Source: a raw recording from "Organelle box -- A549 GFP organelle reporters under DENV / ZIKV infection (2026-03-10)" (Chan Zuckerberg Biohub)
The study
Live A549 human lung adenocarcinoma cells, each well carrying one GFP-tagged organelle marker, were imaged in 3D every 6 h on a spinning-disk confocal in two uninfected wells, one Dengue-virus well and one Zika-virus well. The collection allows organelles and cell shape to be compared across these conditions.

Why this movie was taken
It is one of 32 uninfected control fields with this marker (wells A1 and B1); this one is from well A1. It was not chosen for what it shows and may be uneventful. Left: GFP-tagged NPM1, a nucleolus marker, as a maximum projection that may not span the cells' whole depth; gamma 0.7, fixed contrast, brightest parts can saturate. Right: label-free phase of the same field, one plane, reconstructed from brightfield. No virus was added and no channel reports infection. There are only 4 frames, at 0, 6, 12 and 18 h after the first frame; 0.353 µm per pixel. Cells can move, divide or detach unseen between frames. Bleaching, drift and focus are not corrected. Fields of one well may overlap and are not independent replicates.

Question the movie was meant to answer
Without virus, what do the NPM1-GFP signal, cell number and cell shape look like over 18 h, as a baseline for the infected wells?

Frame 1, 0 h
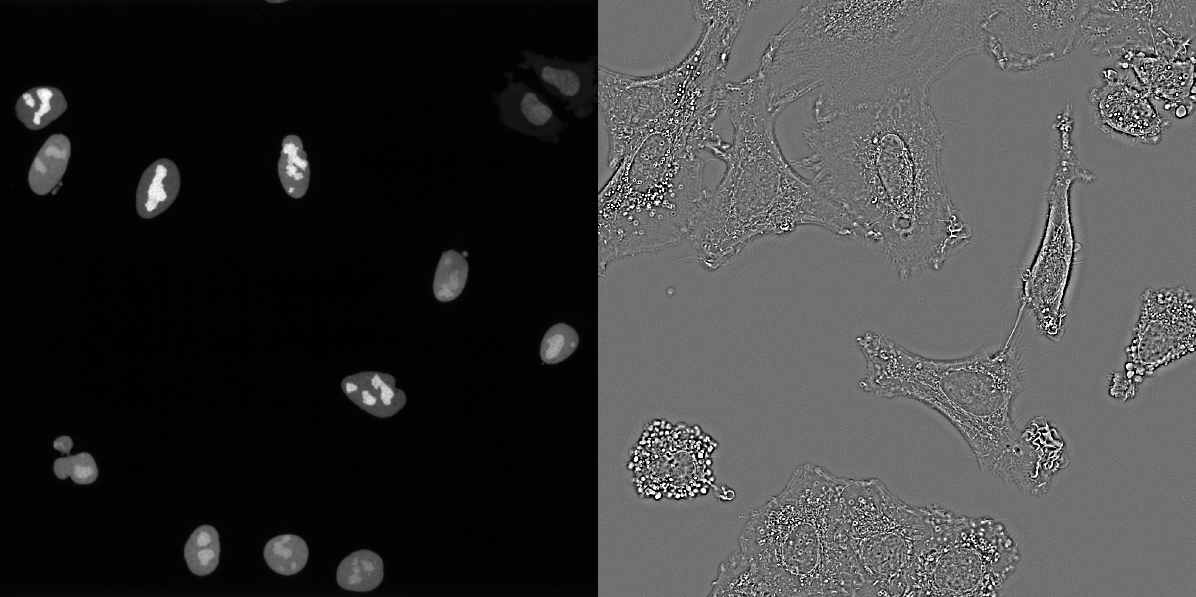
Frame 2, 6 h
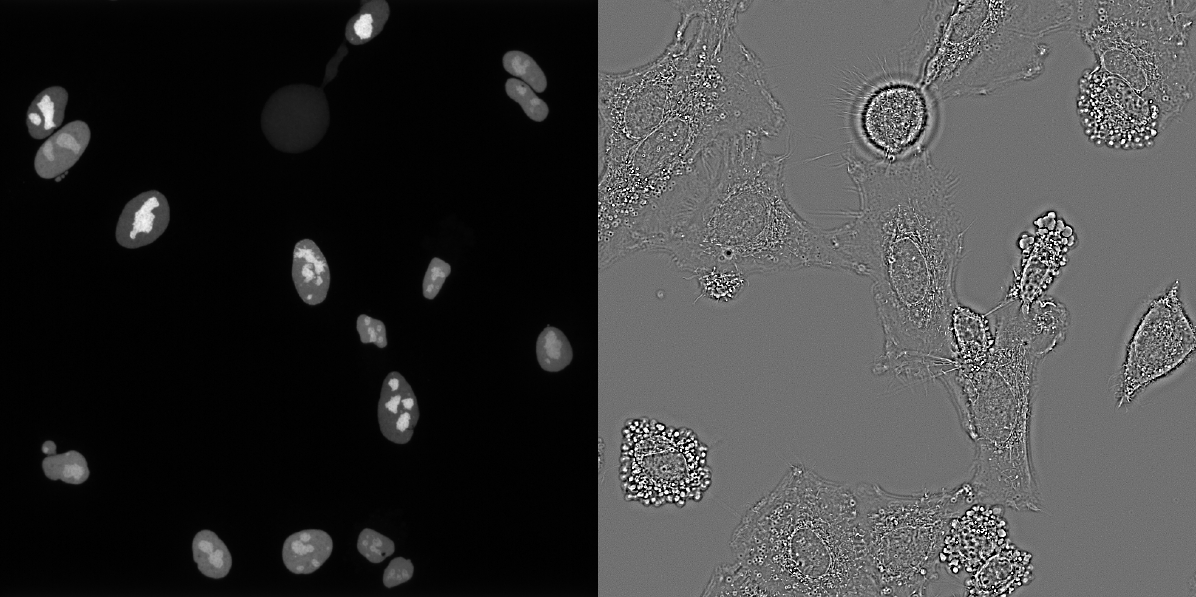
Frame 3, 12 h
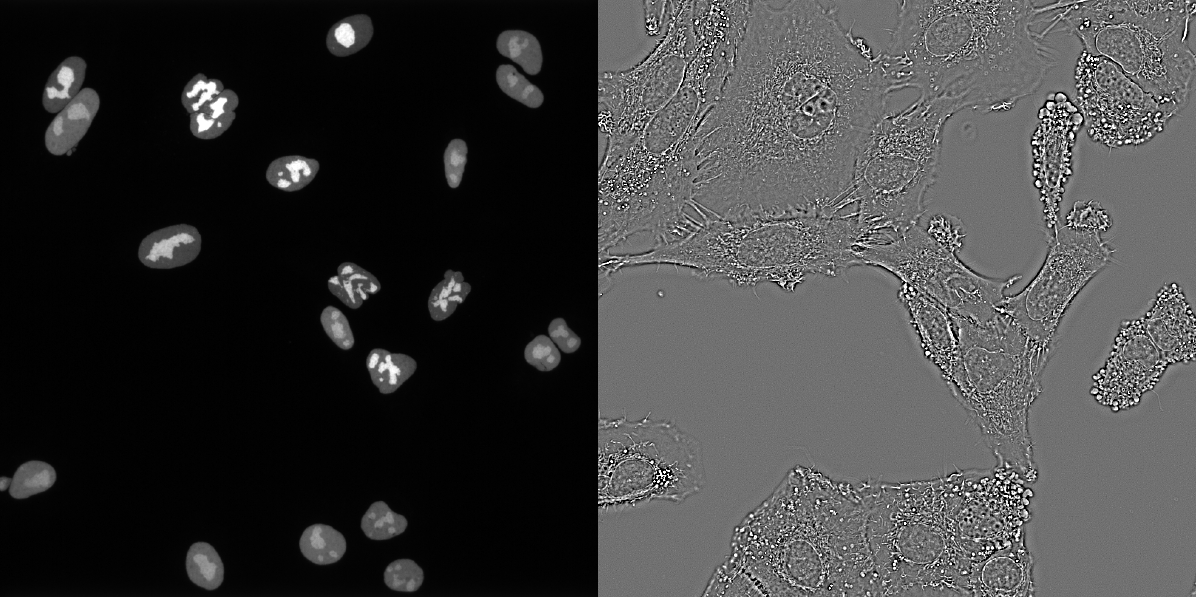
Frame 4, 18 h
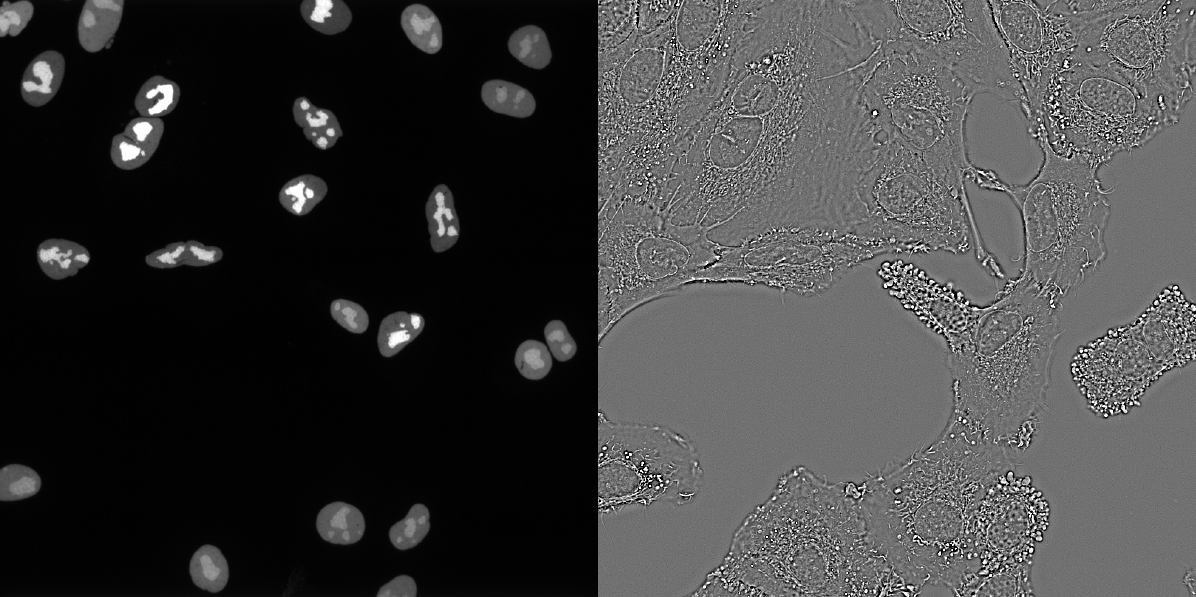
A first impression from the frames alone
Probable mitotic exit without separation, giving a lobed nuclear cluster that opens into two NPM1-rich nuclei in one apparent cytoplasm. The rounded cell at 6 h has dim, diffuse NPM1 and no nucleoli. At 12 h a large flat cell stands there with a multilobed cluster of intense nucleoli, and at 18 h the cluster has become a rounded nucleus beside a deeply cleft one, with no visible cell boundary between them. This suggests failed cytokinesis in an uninfected cell. The cleft nucleus could instead be two nuclei or lobes, so a multipolar exit or partial slippage with multilobed re-formation is also possible. Such cells could be mistaken for a viral effect in the infected wells. The mitotic exit itself was not seen.

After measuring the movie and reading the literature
A control cell may have failed to split
In one uninfected lung-cancer field, a rounded, apparently dividing cell was followed six hours later by a large flat cell with two touching nuclei; a failed split is the likeliest single reading, but neither the division nor a missing cell wall could be shown.

The decisive test could not be made. Whether a membrane lies between the two nuclei cannot be read from one phase plane: two neighbouring nuclei with different NPM1 levels, clearly apart by 18 h, gave boundary scores overlapping those of the candidate. I therefore make no claim from the missing boundary, and lower failed separation to about 50%, for one event in one field.

What is seen is this. At 6 h a rounded cell has retraction fibres, a bright phase rim and NPM1 spread evenly without nucleoli. NPM1 leaves nucleoli in mitosis (established knowledge), so I take it as mitotic, though no plate is visible. At 12 h it is gone. A large flat cell covers formerly bare ground, its nuclear mass centred 31 µm away, lobed and rich in nucleolar NPM1. A straight phase line already crosses that mass, so it may already be two overlapping nuclei. At 18 h two touching outlines are present in both channels, 177 and 252 µm2, the larger one cleft. Projection may have produced the single lobed look at 12 h, but not the two outlines at 18 h.

That the flat cell came from the mitotic cell is inference. Two other divisions can account for the four other new bright nuclei, which form two level-matched pairs, 0.218/0.218 and 0.163/0.150. This pairing was made after the fact. It needs moves of 36-47 µm, a nearest-neighbour tree differs, and two of its four daughter levels fell 8% whereas all six in accepted divisions rose. The alternative tree needs level changes of +48, -31 and -36%, beyond any tracked step. Summed NPM1 does not decide.

The main rivals are two separated daughters pressed together (about 25%), and a cell entering from above while the mitotic one left (about 15%). Tripolar segregation is possible within the leading reading; spindle geometry was never imaged, and no cause is tested.

Similar candidates, equally unproven, occur in two of five other movies, one uninfected and one Zika. This is not a rate and says nothing about a viral effect.

No paper comes with the record. Spontaneous cytokinesis failure with polyploid progeny is reported in undrugged MCF10A (PMC13325660), and regression to binucleate cells has been filmed in chrysotile-treated lung cancer cells (PMC4891019). Even if true, this adds only one example in another line. A raw z-stack, a membrane label and 5-10 min imaging would settle it.

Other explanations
1. Two separated daughters pressed together, boundary unseen: about 25%. Raised after a check, because known separate neighbours show no more boundary. Against: unequal sizes (177 and 252 µm2), a cleft nucleus, overlap at 12 h.
2. The flat cell came from beyond the top edge, and the mitotic cell left or detached: about 15%. The flat cell reaches the top edge and 6-h gaps allow it.
3. Slippage, fusion or a mother that was already binucleate: about 10% together; none tested.
Within the 50%: tripolar or multipolar segregation with failed separation. Three lobes and unequal nuclei fit. A third daughter at (292,172), 19 µm from the mitotic cell and level 0.218 against 0.207-0.218 in the cluster, is possible, but (389,369) has the same level and can be its sister.
Artefact: maximum projection can make stacked or merely adjacent nuclei look joined, and can hide the chromosome plate and the gap between cells. It could therefore have produced the impression of one lobed cluster at 12 h; it cannot have produced the two outlines at 18 h, which phase also shows. Saturation affects nucleoli only.

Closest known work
Nearest: PMC13325660 (opened, passages): spontaneous multipolar mitosis in MCF10A, about 1-2%, with polyploid progeny attributed to cytokinesis failure. Same: no drug, live imaging. Differs: cell line, nuclear dye, large sample. What is left as new is only one unproven example in A549 NPM1-GFP.
PMC4891019 (opened, passages): chrysotile-induced cytokinesis regression to binucleate RPE-1 and LC-HK2 lung cancer cells, filmed. Same endpoint; induced.
PMC6199859 (opened, passages): staurosporine makes polynucleate giant A549; a significant polynucleate fraction was seen in treated but not untreated cultures. Same line; induced.
PMC5180086 (opened, passages): abnormal mitoses more frequent in Zika-infected neural progenitors than mock. Different cells.
PMC6021368 (opened, passages): binucleation after disturbing HIPK2/H2B at the midbody; mechanism only.
PMC6721694 (search opening only): heat-stressed cancer cells become polyploid by slippage, cytokinesis failure or fusion.

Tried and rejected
Boundary test by phase ridge: failed its positive control, so absence of a line is not used as evidence; the contact lines of some controls were also placed imperfectly. Summed NPM1 as a lineage test: undecided. Watershed into three lobes at 12 h: implausible splits, not used. Nearest-neighbour tree, with (397,409) becoming (389,369) undivided and (310,272) giving the dimmer pair: needs changes of +48, -31 and -36%, outside 23 non-dividing steps (-22 to +10%) and 6 daughter values (+10 to +23%); disfavoured, not excluded. GFP strand from the mitotic cell to its neighbour: not a sister bridge, since the neighbour has interphase nucleoli.

